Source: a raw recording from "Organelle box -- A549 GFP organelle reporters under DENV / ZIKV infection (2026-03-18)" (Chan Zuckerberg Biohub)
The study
Live A549 human lung adenocarcinoma cells, each well carrying one GFP-tagged organelle marker, were imaged in 3D every 6 hours on a spinning-disk confocal, either uninfected or infected with Dengue or Zika virus. The collection allows organelle markers to be compared across these conditions.

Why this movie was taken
It is one of 8 Zika fields with this marker, all from well D3; fields may overlap and are not independent replicates. It was not selected for what it shows and may be uneventful. Left panel: GFP-tagged VPS35 (retromer / endosomes), a maximum projection that may not span the cells' whole depth, reduced in size, gamma 0.7, fixed contrast; the brightest parts can saturate. Right panel: label-free phase of the same field, one plane. There are 4 frames, at 0, 6, 12 and 18 h after the first; filming began a few hours after virus was added, at an unstated dose. Scale 0.353 µm per pixel. No channel shows which cells are infected. Cells can move, divide or detach unseen between frames. Bleaching, drift and focus are uncorrected.

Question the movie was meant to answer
Do the VPS35 signal, cell shape or cell number change over 18 h in a Zika-exposed well, and if so, how?

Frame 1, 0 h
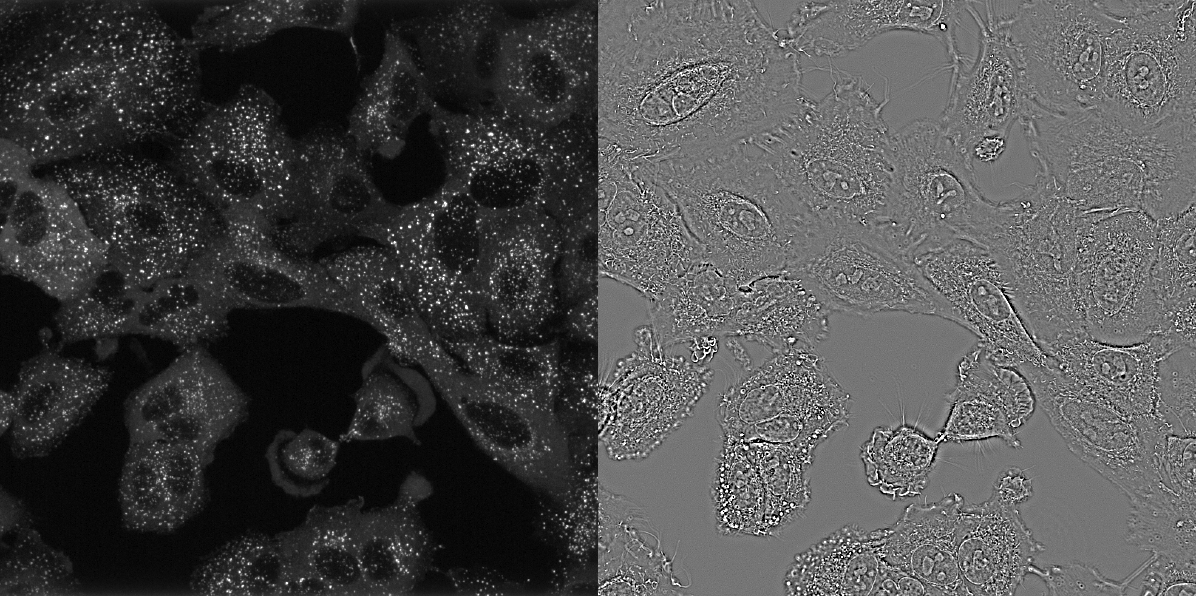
These A549 lung epithelial cells carry GFP on VPS35, the core subunit of retromer. In mammalian cells generally, VPS35 binds VPS26 and VPS29 in the cytosol, then docks on endosomes with the help of Rab7a and sorting nexins such as Snx3 [PMC6031384]. There it rescues receptors and transporters from lysosomal degradation, returning them to the Golgi or plasma membrane. Bright spots therefore report retromer gathered on endosomes, and the haze between them is probably the cytosolic pool.

Zika enters through endosomes, fuses when they acidify, and replicates on ER membranes. The movie asks whether the endosomal system, cell shape or cell number changes as infection could progress. A few hours after exposure, entry may be largely past, but nothing here identifies an infected cell.

At this point retromer is well recruited: most cells hold many separate puncta, some spread through the cytoplasm and some packed into dense patches beside the nucleus, which excludes most of the signal. Puncta and haze differ between neighbours, probably through expression level or cell thickness. The cells form an incomplete monolayer that leaves roughly a fifth of the field bare. In one gap two small, similar cells are probably sisters in late cytokinesis: a thin bridge joins them, and each spreads a thin margin away from it, holding haze but few endosomes. At the lower left, a compact cell already holds two adjoining nuclei. These varied states cannot be attributed to virus without an uninfected comparison.

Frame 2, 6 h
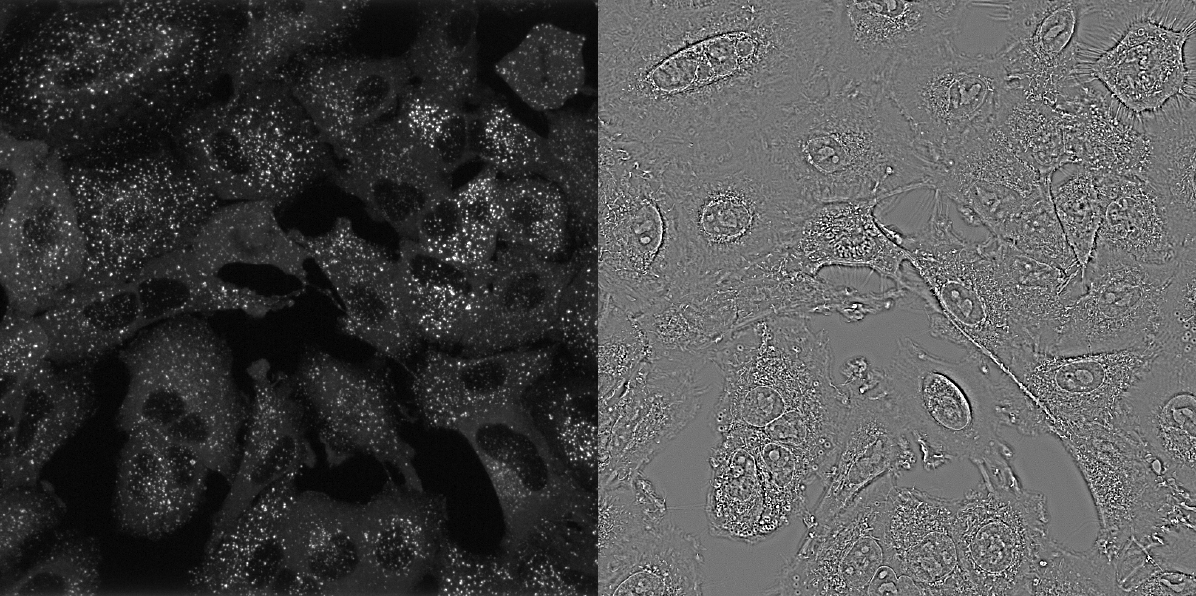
Cells are dividing. The compact cell at the upper right is very probably in metaphase: retraction fibres tether it, it has no nuclear shadow, and a straight band that excludes VPS35 crosses its middle, matching a row of dense bodies in phase. That band is most likely the chromosome plate, with retromer puncta dispersed on both sides. In the centre a second cell shows no nuclear outline, only a rosette of short dense rods, as expected of prometaphase chromosomes, and retraction fibres at its edge. In other cells, focal adhesions are dismantled at mitotic entry, which lets the cell round and leaves such fibres [PMC9106588]. Pulling in of this cell's edges probably helped open the new gaps beside it.

Elsewhere cells have spread into much of the lower gap, and the bare area has fallen from about a fifth of the field to about a tenth. The bridged pair is no longer recognisable; flatter cells lie there, perhaps the same two after finishing division. Widespread cell loss is not evident.

Retromer remains on abundant puncta. Right of centre several cells hold them in dense patches against one side of the nucleus, but other cells had similarly crowded patches at 0 h, and the area of dense packing there is unchanged. These are probably differences between cells, not a new response.

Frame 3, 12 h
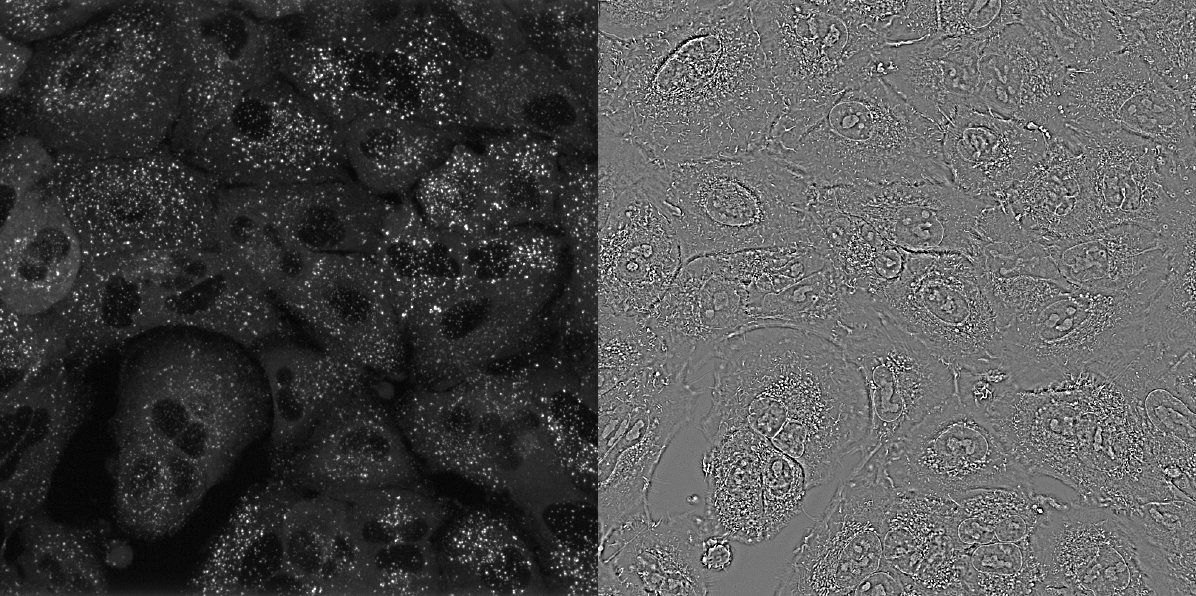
The cells have closed most of their monolayer: the gaps that opened across the middle by 6 h are filled by spread cells in contact. Only about 4% of the field is still bare, mainly a patch at the lower left. Migration and spreading probably did most of this. Division or arrivals from outside probably contributed too, since a rough count by eye gives about 47 nuclei against about 33 at 0 h, some of them in multinucleate cells. No cell is caught in mitosis.

Where the rosette-bearing cell stood at 6 h, there are now two or three small nuclei of unequal size crowded around granular cytoplasm. Chromosomes that fail to separate evenly can be re-enclosed this way, so that mitosis may have gone wrong, but six hours is too long to prove it is the same cell. The metaphase cell at the upper right is no longer identifiable, as expected if it divided and respread.

Beside the bare patch, a broad cell has fanned out a smooth lamella, holding haze but few endosomes at its rim. It still carries two adjoining nuclei, as it did from the start.

Retromer remains on abundant puncta. Dense juxtanuclear patches persist in some cells right of centre and are little changed overall. A small granular rounded body near the bare patch may be a dying cell or fragment. Widespread cell loss is absent, which does not rule out infection.

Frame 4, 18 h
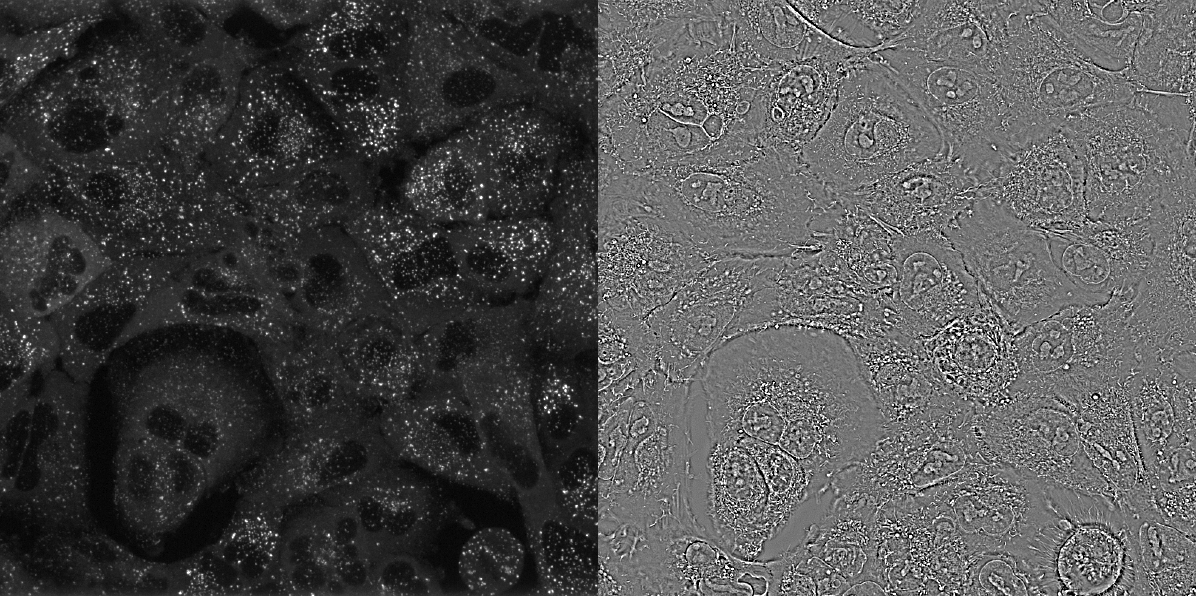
The cells remain a largely continuous, living sheet at 18 h, and they still divide. At the lower right a cell has rounded up, anchored by radiating retraction fibres. It has lost its nuclear shadow; instead a straight band that excludes VPS35 crosses its middle, very probably the metaphase chromosome plate, with retromer puncta dispersed through the cytoplasm on either side.

Retromer still sits on separate endosomes, but fewer of them are bright: bright puncta per area of cell are down by about a quarter from 0 h, while the haze between them is unchanged. The loss is plain in central and lower cells and slight right of centre, where cells keep bright scattered puncta and dense juxtanuclear clusters. Less retromer per endosome, smaller endosomes, thinner spread cells or a change of cells could each cause this. Uniform bleaching alone would also dim the haze.

The bare patch has shrunk to strips on two flanks of the broad binucleate cell and its companions, as neighbours advanced and its own lamella grew. Along its upper margin the lamella now meets them, very thin and sparse in endosomes. A bright cell at the left edge has a nucleus broken into a chain of lobes, and small nuclear fragments persist in the centre. None of this, within this field, shows a Zika effect.

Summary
Retromer recycles cargo from endosomes. Its VPS35 subunit appears here as bright puncta over a haze that is probably cytosolic, and it stayed on abundant, separate endosomes at all four times. At 0 h the A549 cells formed an incomplete monolayer with about a fifth of the field bare, and two small cells joined by a bridge were probably finishing division. By 6 h one cell was very probably in metaphase and another in prometaphase, and the bare area had halved. By 12 h the sheet had nearly closed, with more nuclei; small unequal nuclei lay where the prometaphase cell had been. At 18 h another cell was very probably in metaphase, and bright puncta per cell area had fallen by about a quarter while the haze held steady. Migration and spreading probably did most of the closing, with division and perhaps arrivals adding cells. No channel identifies infected cells, so their part in this is unknown.

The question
Partly: the movie describes changes but cannot assign them to Zika. VPS35 remained punctate throughout. Its clearest change was a fall in bright puncta per cell area, to about 0.73 of the 0 h value at 18 h. Two other fields of this Zika well fell to about 0.69, whereas three fields of an uninfected well ended at about 0.97, 1.05 and 1.28. This is suggestive only: it is one well per condition, the fields may overlap, the uninfected fields were sparser and have no usable 6 h frame, and illumination history or cell thickness could differ. Juxtanuclear clusters occur at every time and in uninfected cells, and their extent right of centre hardly changed. Cells became more spread and connected, bare area falling from about 20% to 2-3%, and the uninfected fields also filled in. Nuclei rose from about 33 to about 47 between 0 and 12 h by a rough count. The cells with retraction fibres at 6 and 18 h were most likely mitotic, so they are not evidence of virus damage. Widespread loss is absent, which does not exclude infection. Replicate wells and an infection marker are needed.

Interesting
Fewer bright VPS35 puncta with unchanged haze hints that less retromer sits on each endosome, or that endosomes become smaller. Confidence is low to moderate, because the decline recurs in three fields but only one well, and the haze also dipped slightly in the other two fields. Measuring puncta in 3D beside a viral antigen stain, across replicate wells, would test whether it follows infection or crowding.

The prometaphase cell at 6 h is followed, at the same place, by small unequal nuclei at 12 and 18 h. A failed or multipolar mitosis would explain this. Zika can cause extra centriolar foci and multipolar spindles in HeLa cells [PMC5303270], but clustered or paired nuclei also occur in uninfected A549 fields, and identity across six hours is a guess. The broad lower-left cell had two adjoining nuclei from 0 h, so it did not become binucleate during the movie. Minute-scale imaging with a chromatin marker would settle what happened.

Both likely metaphase cells carry VPS35 puncta dispersed on either side of the plate. Dispersal could help both daughters inherit retromer endosomes. In other human cells RAB5 endosomes gather at spindle poles at mitotic onset and then disperse, some moving along the spindle [PMC6163544]; whether retromer endosomes do so is not shown here. Tubulin and chromatin labelling in 3D would test it.

